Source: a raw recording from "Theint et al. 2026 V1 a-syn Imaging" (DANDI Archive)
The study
Lewy body dementias involve alpha-synuclein aggregates in cortical neurons and impaired visual perception. Thy1-jRGECO1a mice were injected in primary visual cortex (V1) with alpha-synuclein pre-formed fibrils, which seed aggregates, or a control solution, then imaged awake through a cranial window over the following months.

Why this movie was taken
It is one of many recordings of spontaneous or visually evoked activity. This awake, head-fixed mouse is 6 months after injection; the file does not say which injection. Two-photon imaging of upper-layer V1; the red calcium indicator jRGECO1a brightens in neurons and their processes when they fire and does not report aggregates. Left: fluorescence, fixed contrast. Right: same field, dF/F above each pixel's 30th percentile in this clip, black 0% to white +69%, smoothed; faint flickering grain is photon noise. By protocol, gratings drifting in one of 8 directions were shown to the opposite eye for 1 s, with 3 s gray between; onsets and directions are not in the file. Clip 0 to 59.6 s, 150 frames, each averaging 4 raw frames (10 Hz), so 0.4 s apart; an excerpt (raw frames 640-1239 of 1500). Pixels 1.1 µm. Rigidly aligned; motion in depth remains, bleaching uncorrected. May be rotated or mirrored.

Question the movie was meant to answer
Which cells and processes change in fluorescence during grating presentation, when, and how strongly?

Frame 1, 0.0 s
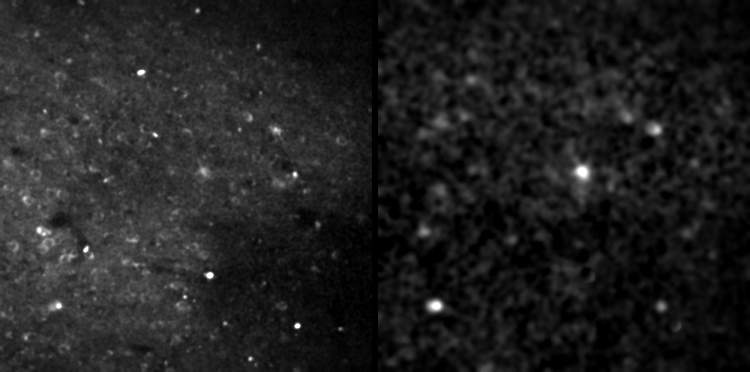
This is upper-layer visual cortex in an awake mouse, where Thy1-driven jRGECO1a labels mainly excitatory pyramidal neurons (PMC6181368). When such a neuron spikes, calcium enters through voltage-gated channels and binds the sensor. In V1 of these mice the signal halves within about 110-180 ms of the last response peak (PMC6181368), so a 0.4 s frame shows bursts rather than single spikes, and a cell that stays bright for several frames is probably still spiking. Many somata appear as dim rings because a nuclear export sequence keeps the sensor out of the nucleus (PMC4846379); the haze between them is neuropil, mostly unresolved dendrites and axons. Dark gaps and streaks are probably blood vessels or their shadows.

Each V1 neuron normally prefers certain grating orientations or directions, so each stimulus should recruit a small subset of cells. The recording asks which ones respond, six months after an injection of either fibrils or control.

The excerpt opens with activity already sparse: two compact sources, near the field centre and at the lower left, are near or above the +69% ceiling, and a few others are weaker, while most somata and neuropil stay near baseline. Faint signal beside the central source may be its dendrites. Several of the brightest spots show little dF/F, so brightness alone is not firing; they may be sensor stored in lysosomes, which is known in this mouse (PMC6181368), or autofluorescent deposits such as lipofuscin. Whether a grating is on is unknown.

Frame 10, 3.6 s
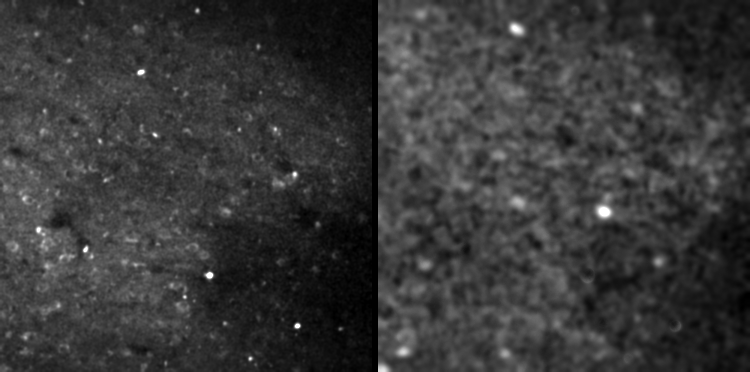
The network passes from a quiet spell into broad, shared activity, with different neurons bursting along the way. The two sources that opened the clip are nearly gone by 0.8 s, as expected when spiking stops and calcium is pumped out, and by 1.2 s almost the whole field is at or below baseline. From 1.6 s a few separate cells brighten toward the upper left; the strongest loses about half its signal by 2.4 s but is still active at 3.2 s, so it probably keeps spiking at a lower rate.

By 3.2 s the neuropil itself rises strongly, and it is brighter still at 3.6 s, about 17% above baseline on average and least in the dim lower right. Two compact sources, one just below the field centre and one near the top edge, last through both frames, while another at upper right is gone by 3.6 s. The diffuse rise probably reflects many dendrites and axons carrying calcium together, driven by a grating or by arousal or running. The rings stay as sharp as before and the constantly bright bodies do not brighten, so a depth shift or a brightness change is an unlikely cause. One rise alone still cannot be assigned to a stimulus.

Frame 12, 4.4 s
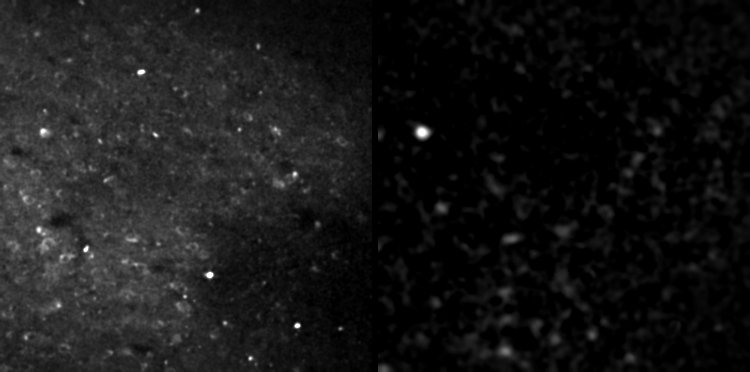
The shared rise ends and one neuron fires strongly on its own while the population falls quiet. The neuropil signal weakens by 4.0 s and is mostly at or below baseline by 4.4 s. Meanwhile an upper-left soma near the left edge, a dim ring at 3.6 s, goes beyond the +69% display ceiling by 4.0 s and is just as bright at 4.4 s. Because jRGECO1a loses half its signal within about 0.2 s in these mice (PMC6181368), this cell must still have been spiking as its neighbours stopped. A weaker spot just below it at 4.0 s is gone a frame later.

The two earlier sources did not last: the one below the field centre is gone by 4.0 s and the one near the top is only faint. A fall from the ceiling to near background in 0.4 s is within the sensor's range, and ring-shaped somata stay as sharp through the drop, so the collapse is mainly a real fall in activity. Whether the upper-left cell's late burst follows a grating cannot be told from one event.

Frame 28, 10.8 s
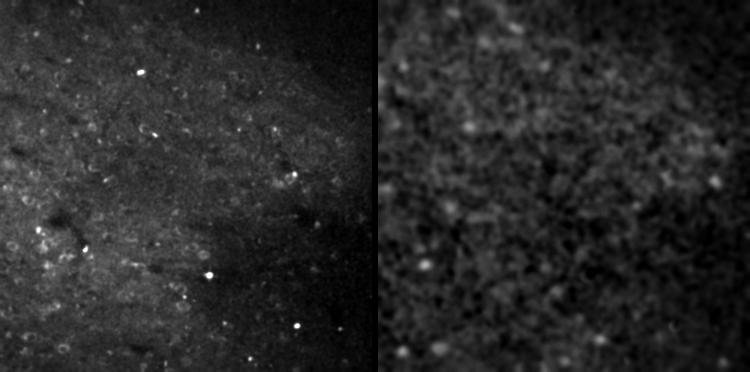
The network swings twice from near-silence into shared activity, with a mostly different handful of neurons standing out each time. The late upper-left neuron's burst is over by 5.2 s and the field is quiet. At 6.4 s several separate neurons brighten over a patchy neuropil rise. By 7.6 s the neuropil is more evenly raised, while those cells have faded, so its calcium signal does not simply follow the brightest somata. After near-silence at 8.4-8.8 s, neuropil rises again at 9.6 s and is brighter by 10.8 s, especially in the upper half. A neuron near the upper-left corner, the one that fired from 1.6 s, flares at 9.6 s and is much weaker at 10.8 s.

Three sites therefore recur: that neuron, a soma just below the centre (weakly at 6.4, clearly at 9.6 s) and a lower-left source (6.0-6.8 and 10.4-10.8 s), so some cells are re-recruited.

The lulls near 1.2, 4.8 and 8.4 s are roughly 4 s apart, and the neuropil peaks at 3.6 and 7.6 s are exactly 4 s apart. That fits the grating cycle and makes visual drive more plausible, though an arousal rhythm is not excluded.

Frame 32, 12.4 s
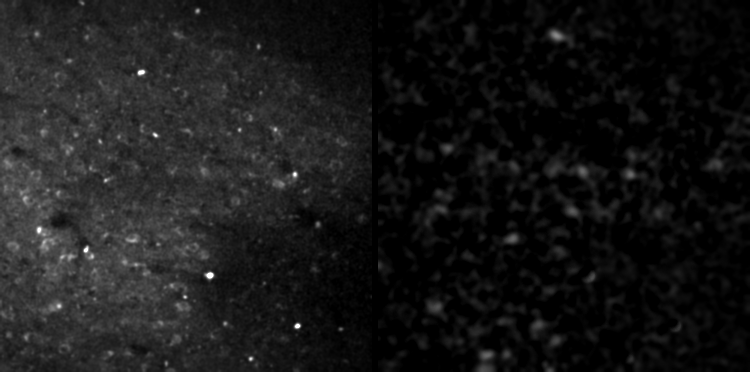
As the shared activity subsides, a cluster of mostly left-side neurons fires in quick succession before the network quiets again. Neuropil calcium is already lower at 11.2 s, yet a neuron left of centre nears the display ceiling then, with a faint streak beside it that may be a dendrite; signal there weakens by 11.6 s and more by 12.0 s. A soma just below the centre, probably the one recruited earlier, also brightens weakly at 11.2 s. At 11.6 s several cells in the lower left stand out together, including a clearly visible ring-shaped soma, while a corner cell has climbed since 10.8 s.

Two of the cells active at 11.6-12.0 s are the centre neuron and the lower-left neuron that opened the clip together at 0.0 s. Their joint return suggests they share a preferred input, perhaps one grating direction.

These staggered peaks point to separate bursts, since depth motion alone would shift neighbours together. By 12.4 s most of the field has fallen back to baseline, with the rings still as sharp as before, so the quiet is mostly real.

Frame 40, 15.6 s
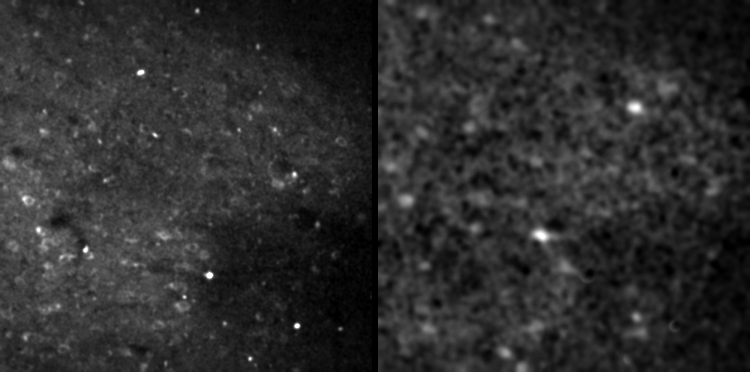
The network falls into its deepest silence so far, then rebuilds in steps: a local group of neurons, then single cells elsewhere, then broad activity. At 12.8-13.2 s almost every pixel is at or below baseline. The constantly bright bodies do not dim with it, so this is not a change in illumination.

By 13.6 s a ring-shaped lower-left soma has reached the display ceiling while neuropil stays low. It remains bright at 14.0 s, joined by a neuron below it and a weaker one toward the centre. All three fade by 14.4 s as two immediate neighbours brighten, probably because local inputs recruit nearby cells at slightly different times. At 14.8 s an upper-left neuron that was active at 10.8-11.2 s bursts to the ceiling, then weakens by 15.2 s.

Neuropil rises weakly at 14.0 s, dips at 14.4 s and climbs through 15.6 s. A source left of centre strengthens from 15.2 to 15.6 s, and another flares at upper right. The 12.8 s low and the 15.6 s peak both fall on the 4 s rhythm; the smaller 14.0 s rise is local and probably reflects activity between stimuli.

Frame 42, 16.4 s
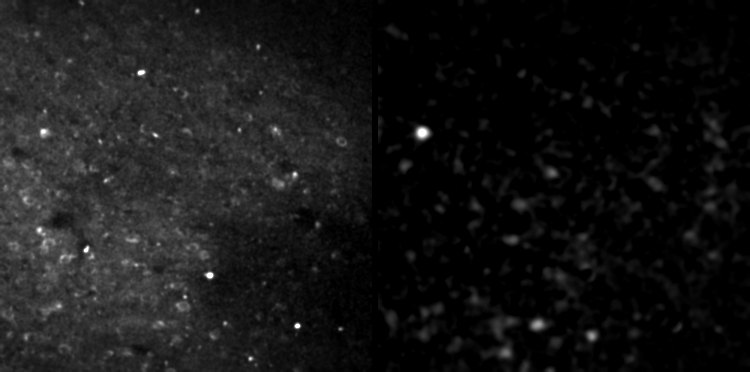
The shared activity collapses within 0.8 s while one upper-left neuron fires hard against the trend. It is the same cell that stayed bright at 4.0-4.4 s: its soma, only a dim spot at 15.6 s, exceeds the display ceiling at 16.0 s and is still very bright at 16.4 s. Its neighbours do not brighten with it, so a burst of spikes is more likely than a depth shift. The two bursts are 12.0 s, or three 4 s periods, apart, and each starts in the frame after the neuropil peak. This neuron therefore has its own late timing, as expected of a cell that responds slowly or to a grating's offset.

The sources left of centre and at upper right lose most of their signal by 16.0 s, within what this fast sensor allows once spiking stops. Several neurons near the bottom hold up better, one of them strengthening at 16.4 s as neuropil falls almost to baseline, most completely in the upper half. Ring-shaped somata remain as sharp as before, so the fall is mostly a real drop in activity.

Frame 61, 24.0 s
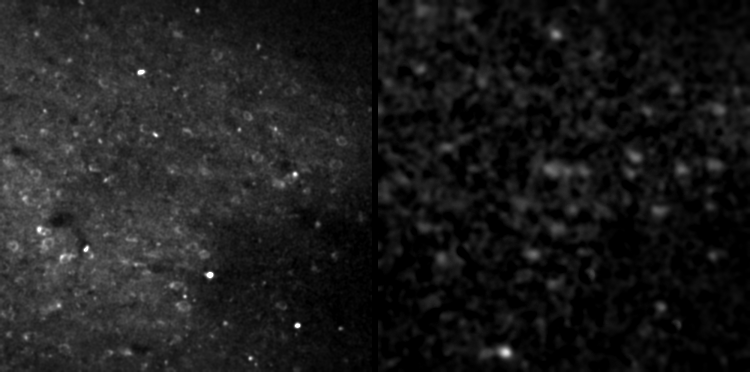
The network runs through two more cycles of near-silence and modest shared activity, and the late upper-left neuron fires again. Silence is almost complete at 17.2 s. At 18.8 s a few left-side cells stand out while the right and lower regions are nearly silent; neuropil is raised quite evenly at 19.6-20.0 s with few strong somata, suggesting weak input shared across many processes.

As that rise collapses, the upper-left neuron of 4.0 and 16.0 s brightens at 20.0 s and peaks at 20.4 s, joined by a stronger neighbour just below it. This third late burst comes 4.0 s after the second, so its timing looks tied to the rhythm.

After another silence at 21.2 s, activity gathers in a few left-edge cells and a patch at upper right, then by 22.8 s in other right-side neurons. Neuropil peaks at 23.6 s, again 4.0 s after the last peak, when the centre neuron of 0.0 and 11.6 s is modestly active. At 24.0 s several ring-shaped somata on the right and a pair near the centre remain active.

One neuron near the bottom edge is active at 15.6-16.4, faintly at 20.0 and strongly at 24.0 s, but not between, a further hint of stimulus locking.

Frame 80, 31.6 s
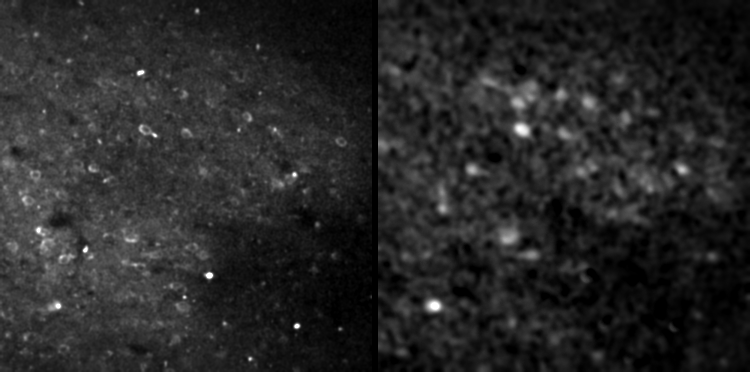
The network passes through two deep silences with a brief shared rise between them, and after the second many neurons fire together. Almost every pixel is at baseline at 24.8 s. At 25.2 s, when the rings blur slightly, only a few cells on the left and a soma below the centre stand out. By 26.4 s separate neurons are active in the middle and along the left and top edges.

Neuropil jumps at 27.6 s, when a left-side soma nears the ceiling and a lower-right one is active. It weakens by 28.0 s, leaving one strong source below the centre, and by 29.2-29.6 s the field is silent again.

Neuropil rises weakly at 30.4 s and more strongly by 31.6 s, when a group of upper-half somata brightens. A ring-shaped soma there and the lower-left neuron of 0.0 and 11.6 s are near the ceiling, and the centre neuron that fired with it before is modestly active. Elongated signals among the active cells may be dendrites.

The peaks at 27.6 and 31.6 s are 4.0 s apart, as were those at 19.6 and 23.6 s. So regular a spacing makes visual drive likely, although movement or arousal locked to the stimulus could contribute.

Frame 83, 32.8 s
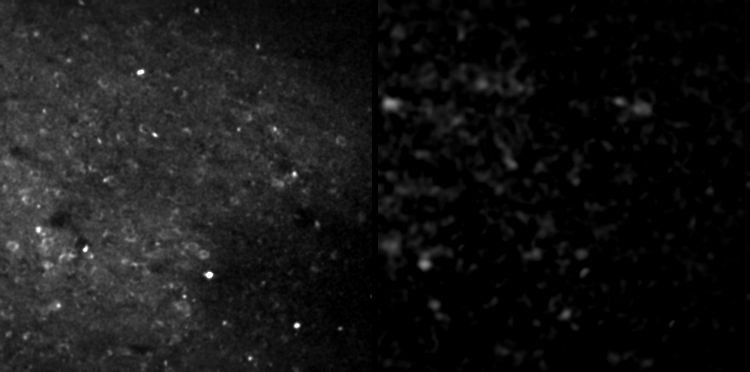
The shared burst breaks up unevenly: the upper-half somata fall first, a few neurons carry on, and the neuropil then collapses. The strong ring-shaped soma drops from the display ceiling to near baseline by 32.0 s. Thy1-jRGECO1a halves in under 0.2 s in V1 (PMC6181368), so this fits a burst that simply stopped; the ring also dims in the fluorescence as its calcium falls.

The lower-left source instead fades over about 1.2 s, much longer than the sensor needs, so it probably keeps spiking at a falling rate. The centre neuron stays modestly active beside it through 32.4 s, the third time the two have been active in the same rise. Two right-side neurons peak in turn, one at 32.0 s and its upper neighbour at 32.4 s, a stagger that suggests separate spiking.

Neuropil weakens gradually until 32.4 s, then falls almost to baseline by 32.8 s, most completely on the right, while a left-edge cell brightens modestly. Ring sharpness does not change, so this is a real decline that follows the 31.6 s peak as earlier lulls followed theirs.

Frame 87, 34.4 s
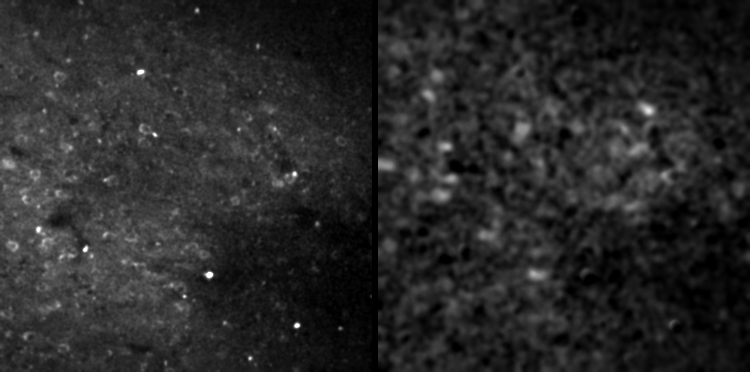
The network drops into near-silence, then restarts abruptly, with neuropil and separate neurons rising together. The left-edge cell that was active at 32.8 s has nearly lost its signal by 33.2 s, and almost every pixel stays at or below baseline through 33.6 s. The small crescents that persist hug the rims of constantly bright bodies, so they reflect slight sideways motion rather than firing.

At 34.0 s weak neuropil calcium appears, mainly across the middle and right, while a left-side soma is already modestly active. By 34.4 s neuropil is raised almost everywhere, least in the dim lower right, with several left-side neurons, one at upper right and one below the centre standing out. At 0.4 s per frame the order of diffuse input and spiking cannot be resolved.

The low at 33.2-33.6 s comes 4.0 s after the one at 29.2-29.6 s, in step with the rhythm. The rise at 34.4 s, however, comes only 2.8 s after the 31.6 s peak, so it may be spontaneous rather than driven by the next grating.

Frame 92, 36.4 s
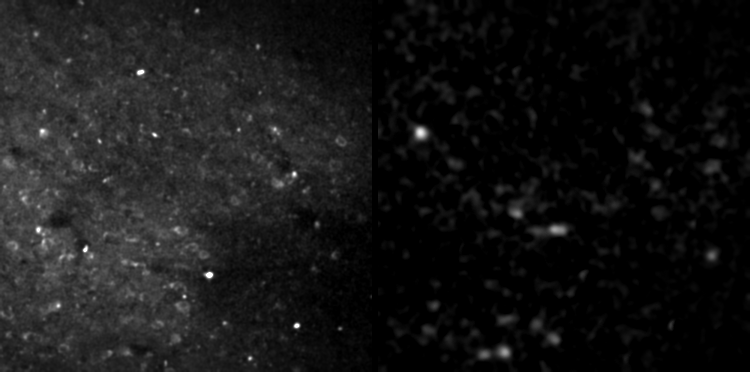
The shared input now gives way to a relay of separate bursts, ending with a few neurons still active in an otherwise quiet network. By 34.8 s, with the neuropil still raised, a left-edge ring-shaped soma, an upper-middle cell and two adjacent right-side sources are bright. The right-side pair fades by 35.2 s as a neighbour brightens, while the left-edge soma lasts through that frame, then loses its signal by 35.6 s, when only weak, even neuropil calcium remains. That weak plateau falls where the next 4 s peak was due, so the earlier rise came ahead of the rhythm.

At 36.0 s the late upper-left neuron fires again, the same cell as at 4.0, 16.0 and 20.0 s, and it stays bright at 36.4 s as the neuropil reaches baseline. All four bursts start a whole number of 4 s periods apart, so this neuron follows the rhythm even when the shared rise does not. That points to a stimulus-locked response, late after onset or at offset, rather than unrelated input. An elongated source below the centre, perhaps a soma with a dendrite and also active at 4.0 s, persists with it, as do cells near the bottom edge. Rings stay sharp through this quiet, so it is mainly a real drop.

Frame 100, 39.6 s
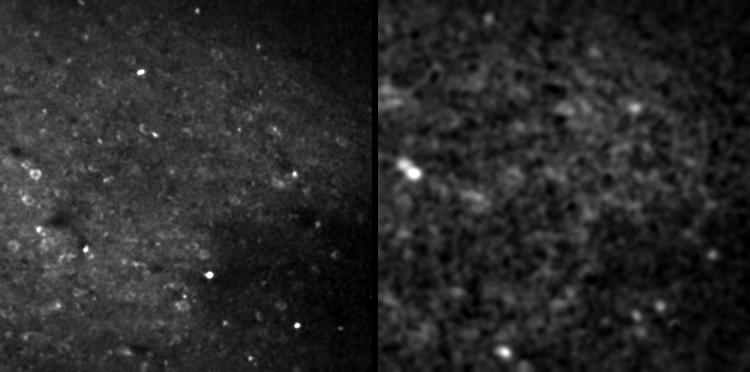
After a near-total silence, two separate waves of shared input rise, and a different neuron stands out with each. At 36.8 s almost every pixel is at or below baseline, and the upper-left neuron's burst has dropped from near the ceiling within 0.4 s, as this fast sensor allows when spiking stops. The low comes 3.6 s after the last.

By 37.6 s neuropil calcium is back and several somata are active. One right of centre, weakly active at 26.8 s, exceeds the ceiling at 38.0 s and outlasts the neuropil at 38.4 s, so it probably kept spiking; it is gone by 39.2 s.

A ring-shaped left-side soma then fires strongly while neuropil is still low, and an adjacent source joins it at 39.6 s as neuropil rises widely. Here the burst leads the shared rise, so a neuron need not wait for the diffuse input.

Only the second wave falls on the rhythm of the earlier peaks, two periods after 31.6 s. The first, about 2 s earlier, is probably spontaneous activity between stimuli, so a rise by itself does not mark a grating.

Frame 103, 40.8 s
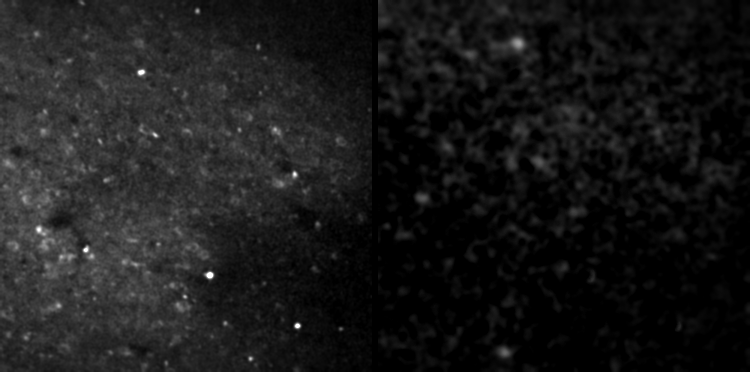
The shared input roughly halves within 0.4 s and then ebbs, leaving a few separate bursts that die away. At 40.0 s the left-side soma has lost much of its signal while its ring is still visible, so its calcium has probably fallen as spiking stopped; its adjacent source now outshines it. A neuron below the centre fires as the neuropil drops and fades through 40.4 s, while a weaker source to its left lasts only one frame. The late upper-left neuron is also active, weakly, at 40.0-40.4 s, again just after the shared peak.

By 40.8 s the lower half is close to baseline, but the upper half still carries some neuropil signal, with one modest source near the top and a faint one at the bottom edge, so this is a shallow lull beside the near-total silences before it. The left-side ring and many others blur at 40.4-40.8 s, so a small focus shift may exaggerate the drop. The lull comes 4.0 s after the last, as the grating cycle predicts.

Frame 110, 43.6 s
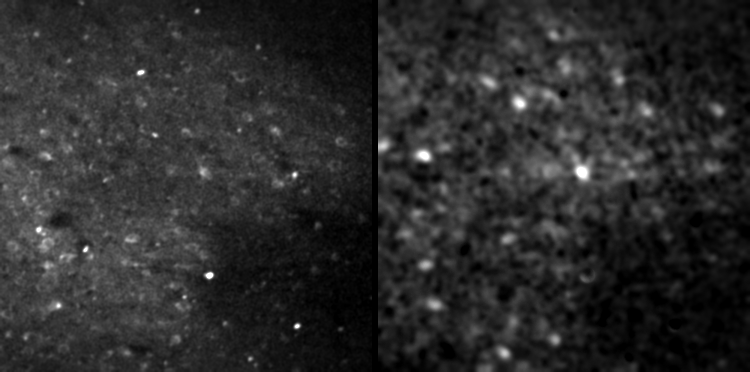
The network makes a moderate shared rise, subsides only partly, then re-ignites abruptly with many neurons firing together. At 41.2 s neuropil calcium returns as separate left-side and bottom-edge neurons burst, and at 41.6 s it is strongest in the upper half. One neuron left of centre is gone by then, whereas the lower-left neuron and the bottom-edge one stay bright, which suggests longer spiking.

By 42.4 s the neuropil has weakened, and another lower-left neuron and one at lower right stand out. Both weaken by 43.2 s, but neuropil is still slightly above baseline, so the network has not gone silent.

Within the next 0.4 s, neuropil rises and neurons near the centre, in the upper middle and at the left side exceed the ceiling. Short streaks beside the central soma may be dendrites. The lower-left neuron from 41.2 s returns more weakly beside the central one, so the two cells that fired together at 0.0, 11.6 and 31.6 s are active together a fourth time. The imaging plane is just starting to shift at 43.6 s, but that pairing and the dim neighbours favour selective firing.

The new burst comes 4.0 s after the 39.6 s peak, in step with the rhythm; the 41.6 s rise does not fit it.

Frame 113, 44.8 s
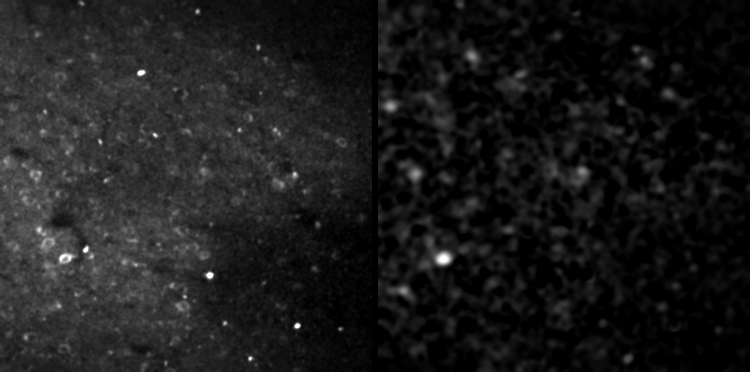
The shared burst peaks and then falls away, but the imaging plane moves in depth at 44.0-44.4 s, so its size is exaggerated. In those two frames many familiar rings blur, others appear and several constantly bright bodies dim; by 44.8 s the usual plane is back. A startle or body movement accompanying the burst could cause this.

Neuropil calcium is highest at 44.0 s, yet the upper-middle neuron has lost much of its signal, while the central one is still bright and fades through 44.4 s. A soma next to the still-active left-side cell exceeds the ceiling, and so does a ring-shaped right-side soma with a streak beside it, probably a dendrite. By 44.4 s several neurons near the centre join as the neuropil eases. Spiking and refocusing cannot be separated for cells seen well only in these two frames; the central neuron, already bright at 43.6 s, is more secure.

At 44.8 s, back in the usual plane, neuropil is low but not silent, and a ring-shaped lower-left soma, the one that burst at 13.6-14.0 s, fires strongly. This shallow lull follows the one at 40.8 s by 4.0 s.

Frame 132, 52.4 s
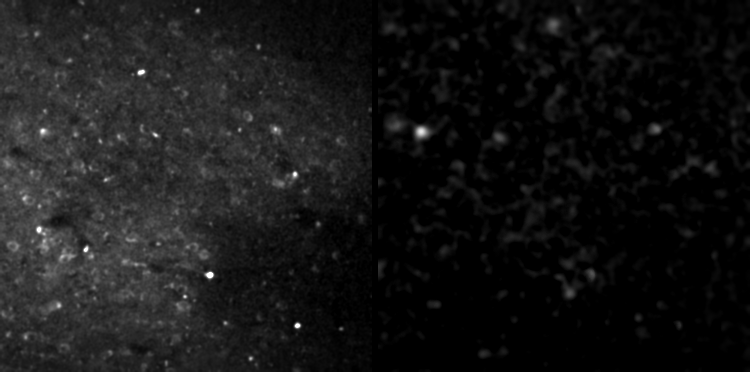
The network runs through two more cycles, each a modest shared rise followed by near-silence, and the late upper-left neuron closes both. At 45.2-45.6 s a ring-shaped left-side soma exceeds the ceiling as weak activity gathers in the lower half; the field then quiets, reaching its low at 46.4 s. By 47.2 s, with neuropil only weakly raised, the same soma and a lower-left neuron reach the ceiling, and neuropil peaks at 47.6 s.

The upper-left neuron of 4.0, 16.0, 20.0, 36.0 and 40.0 s fires at 48.0-48.4 s as that rise fades. At 48.8 s a neuron left of centre and a right-side soma still stand out, and at 49.2 s the silence is complete, one of the deepest of the clip.

Neuropil returns strongest in the lower half at 50.0 s, suggesting regionally uneven input, while a soma near the upper-left corner fires strongly and is still active at 51.6 s. A second, more even rise at 51.2 s falls on the rhythm.

As it ends, the late neuron fires again at 52.0-52.4 s, almost alone. Its seven bursts occupy the same narrow part of the 4 s cycle and never appear elsewhere, so a stimulus-locked response, restricted to some gratings, is the simplest reading.

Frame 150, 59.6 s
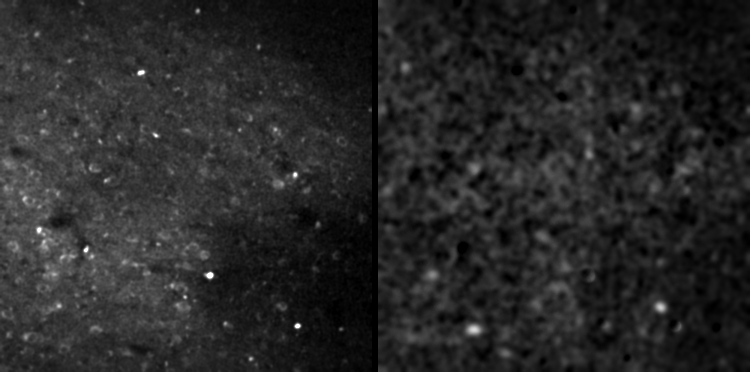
The network falls into its deepest silence, makes a patchy rise, falls quiet again, then ends the clip with input shared widely but few neurons bursting. The late neuron's burst is over by 52.8 s and at 53.2 s almost nothing is active. By 53.6 s weak neuropil calcium is back, mostly in the upper half; it is more even at 54.8 s and peaks at 55.6 s. At 56.0 s an upper-left soma exceeds the ceiling, but its signal is gone in the 56.8-57.2 s lull. A left-edge soma bursts at 58.0 s, several upper-half neurons are active at 58.4 s, and by 59.6 s neuropil is raised almost everywhere while two lower neurons stand out.

The constantly bright bodies stay dark in dF/F at 59.6 s, which argues against a simple brightness change and supports their not firing.

A ring-shaped lower-right neuron is weakly active at 56.0 s and strongly at 59.6 s but not between. It has also fired at other phases, such as 42.4 s, so it is less clearly locked than the late upper-left cell.

The peaks at 55.6 and 59.6 s are again 4.0 s apart and in phase with those at 3.6 and 7.6 s, so the rhythm has held for the whole minute. That makes visual drive the likely cause, but without stimulus times no response can be assigned to a particular grating.

